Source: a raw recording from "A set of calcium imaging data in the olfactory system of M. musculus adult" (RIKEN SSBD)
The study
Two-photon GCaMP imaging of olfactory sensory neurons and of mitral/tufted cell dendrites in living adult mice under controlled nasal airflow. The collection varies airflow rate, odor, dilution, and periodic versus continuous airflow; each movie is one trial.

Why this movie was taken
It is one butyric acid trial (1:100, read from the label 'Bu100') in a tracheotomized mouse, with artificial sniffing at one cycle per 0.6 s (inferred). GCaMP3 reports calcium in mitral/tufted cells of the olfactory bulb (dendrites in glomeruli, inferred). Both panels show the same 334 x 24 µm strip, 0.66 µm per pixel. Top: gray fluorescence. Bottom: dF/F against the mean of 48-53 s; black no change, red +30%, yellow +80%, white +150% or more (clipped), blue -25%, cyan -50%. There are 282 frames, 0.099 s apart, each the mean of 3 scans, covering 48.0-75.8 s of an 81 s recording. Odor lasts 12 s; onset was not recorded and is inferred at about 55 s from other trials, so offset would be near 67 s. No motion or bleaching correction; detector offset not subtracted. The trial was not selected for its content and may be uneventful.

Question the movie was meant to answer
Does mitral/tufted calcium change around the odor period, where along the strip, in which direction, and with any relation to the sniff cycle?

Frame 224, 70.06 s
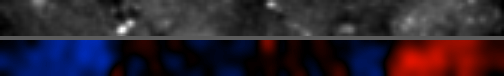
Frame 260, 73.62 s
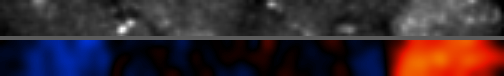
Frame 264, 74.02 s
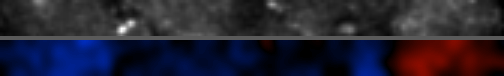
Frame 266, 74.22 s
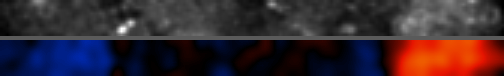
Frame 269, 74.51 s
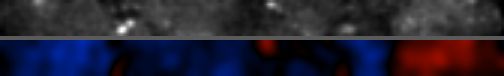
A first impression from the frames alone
After odor, one glomerular patch gains sniff-locked volleys while its co-responders lose theirs. All three areas responded to butyric acid once per sniff. Afterward the far-end mitral/tufted dendrites pulse at about +33 to +41% per cycle, roughly three times their largest pre-odor volley. The opposite patch sits flat near -13% and the curved-structure area near -8%, with almost no rhythm, although the opposite patch pulsed weakly before odor. The late crests grow, hold and return to the pre-odor phase, which lingering odor should not do. Inference: odor history may reassign airflow drive among glomeruli, through recovery or sensitization of sensory axons, release from presynaptic GABA, or centrifugal drive. A change in nasal flow when the odor valve switches is a non-neural alternative.

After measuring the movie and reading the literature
After butyric acid, neighbouring glomeruli change in opposite directions
In a single trial in one mouse, three smell-processing areas all responded to butyric acid, but 3 to 9 seconds after it stopped one pulsed with each artificial sniff almost three times more strongly than before, while the other two lay below their starting level and one of them almost stopped pulsing.

First, what is missing: this is one trial with no repeat, blank, dilution series or axon imaging. The pattern is secure in this recording; its cause is not.

Mitral and tufted cells receive a rhythm from the nose even in clean air. Here three areas of one strip, presumably separate glomeruli, followed it weakly before butyric acid, strongly during it, and then parted ways.

The far patch went from 0.089 to 0.256 dF/F per cycle, on a mean raised by 0.19. The left patch fell from 0.044 to 0.007 and sat 12% below baseline. The curved-structure area sat 7% below baseline but kept a rhythm, 0.039 to 0.023. From 70.2 s, 9 of 9 far cycles exceeded all 12 pre-odor cycles and 9 of 9 left cycles fell below them all; for the curved area only 3 of 9 did. The far gain took about three seconds: the first four cycles were within the pre-odor range.

Movement or display is unlikely. Landmarks stayed within a quarter pixel and the late far pulses occupy the territory of the odor response, map correlation 0.95. Six frames per cycle are enough to avoid aliasing. Nor is it simply more air: the mid strip pulsed 0.072 before and 0.061 after, which also shows the artificial sniff kept running.

Two explanations stay close. In the first (40%), odor history alters each glomerulus differently. The far pulses hold to the end of the movie and come 110-130 ms later than during odor. But the claimed return to the pre-odor phase is weaker than first stated: it depends on the assumed sniff frequency, and relative to the mid strip far moved by about 55 ms.

In the second (38%), traces of butyric acid linger and excite the most sensitive glomerulus. The far patch rose first, by one frame, and highest. A dilute odor may act later in the sniff, and recovery from adaptation could hide washout, so the first reader's dismissal is too strong. The nearest paper I opened blames incomplete clearance for small post-odor transients, and glomeruli differ widely in sensitivity. Slow state drift gets 12%, local flow change 7%.

Suppression after strong drive is compatible with habituation. Odor afterimages in the bulb are known by title, from a paper that could not be opened, and the likely source paper was not readable. What remains new against papers I opened is the slow-growing gain in one area beside lowered co-responders.

The decisive tests are clean-air trials with the same valve switching, repeats of this field, and lower dilutions: if very dilute butyric acid drives only the far patch at the late phase, lingering odor wins. Imaging sensory axons would place the change.

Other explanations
1. Leftover butyric acid at low dose driving the most sensitive glomerulus (about 38%). For: far rises one frame before the other areas (+0.20 at 55.32 s, others near 0), peaks highest, and its post map equals its odor map (r=0.95). Recovery from adaptation could produce the slow growth, and weaker odor may evoke later pulses, so the first reader's phase argument does not exclude it. Short & Wachowiak blame incomplete clearance for small post-odor transients. Against: no decline over 8.5 s; the left patch, nearly as strong in late odor, shows none of it. Untested: a dilution series.

2. Spontaneous drift in network or anesthetic state (about 12%). For: far already had larger pulses near 51 and 52.7 s; baseline is short. Against: far and left covaried positively before odor (r=0.46) but diverge after it, starting at offset.

3. Nasal flow change at valve switching (about 7%). For: mid strip phase moved about 29 deg (50 ms) later at 1.67 Hz, and mid and far cycle amplitudes recover together (r=0.68). Against: mid swing 0.072 to 0.061, and left falls while far rises. Locally redistributed flow is not excluded.

4. Focus, motion, bleaching or processing artefact (about 3%). Averaging 3 scans to 0.099 s leaves 6 frames per cycle, too fine to alias the rhythm; the 4 um blur is far smaller than the patch separations; the 48-53 s reference is fixed, so it scales an area but cannot create a change of rhythm between pre and post. Two-dimensional strip data cannot exclude a small axial shift, but landmarks are stable and patches change in opposite directions. Bleaching could add to the left dimming; neighbouring bright spots fall only 1.7%. The cut at 75.8 s hides whether the effect ends.

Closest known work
Nearest paper opened: PMC6597857 (Short & Wachowiak 2019; passages read). Same: mitral/tufted calcium under artificial inhalation, small transients just after odor (put down to incomplete clearance), and clean-air responses in a minority of superficial tufted cells. What is left as new here: pulses that grow for about 3 s and then hold in one area while two co-responders lie below baseline, one nearly without rhythm.

Patterson, Lagier & Carleton 2013 (PMC3761593): tried to open, not in the collection; known only by title, cited in PMC8059884. Bulb odor representations persist as an 'afterimage'. Probably the same broad kind; whether it shows opposite sniff-locked changes is unchecked, so even the remainder may be known.

Matsumoto 2009 (odor-induced persistent discharge of mitral cells): not opened, seen only as a citation.

PMC8059884 (passages read): glutamate onto mitral/tufted dendrites varies by glomerulus, including prolonged increases returning slowly after offset. Differs: decay, not growth.

PMC4585128 (passages read): 30 s odor lowers later glomerular responses for minutes, put down to sensory adaptation. Compatible with the lowered areas, not the gain.

PMC3578271 (passages read): transient odor-OFF responses in juxtaglomerular cells; sniff-locking not seen in the passages.

PMC9352350 (passages read): glomeruli differ in odor sensitivity; glomeruli tuned to acids, aldehydes and esters respond to the acids at 100-1000x lower concentrations. Supports the leftover-odor rival.

PMC7378796 (passages read): sniff-locking of olfactory neurons. PMC3027679 (keyword passages): nasal flow reshapes bulbar response; nothing on aftereffects seen.

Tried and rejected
Gray-panel measurement gave the same pattern but larger percentages (far mean +46%, left -24%), because display contrast alters the offset; the dF/F panel was used for numbers. First registration attempt failed on a library argument and was replaced by a grid search. Whole-strip and patch image correlations fell because brightness changed, so the non-responding centre was used for drift. General flow increase and focus shift were tested and disfavoured. An exact return to pre-odor phase was tested and withdrawn: it depends on the assumed frequency and fails relative to the mid strip. The argument that phase rules out lingering odor was rejected. All ten literature searches were used; the eleventh was refused.

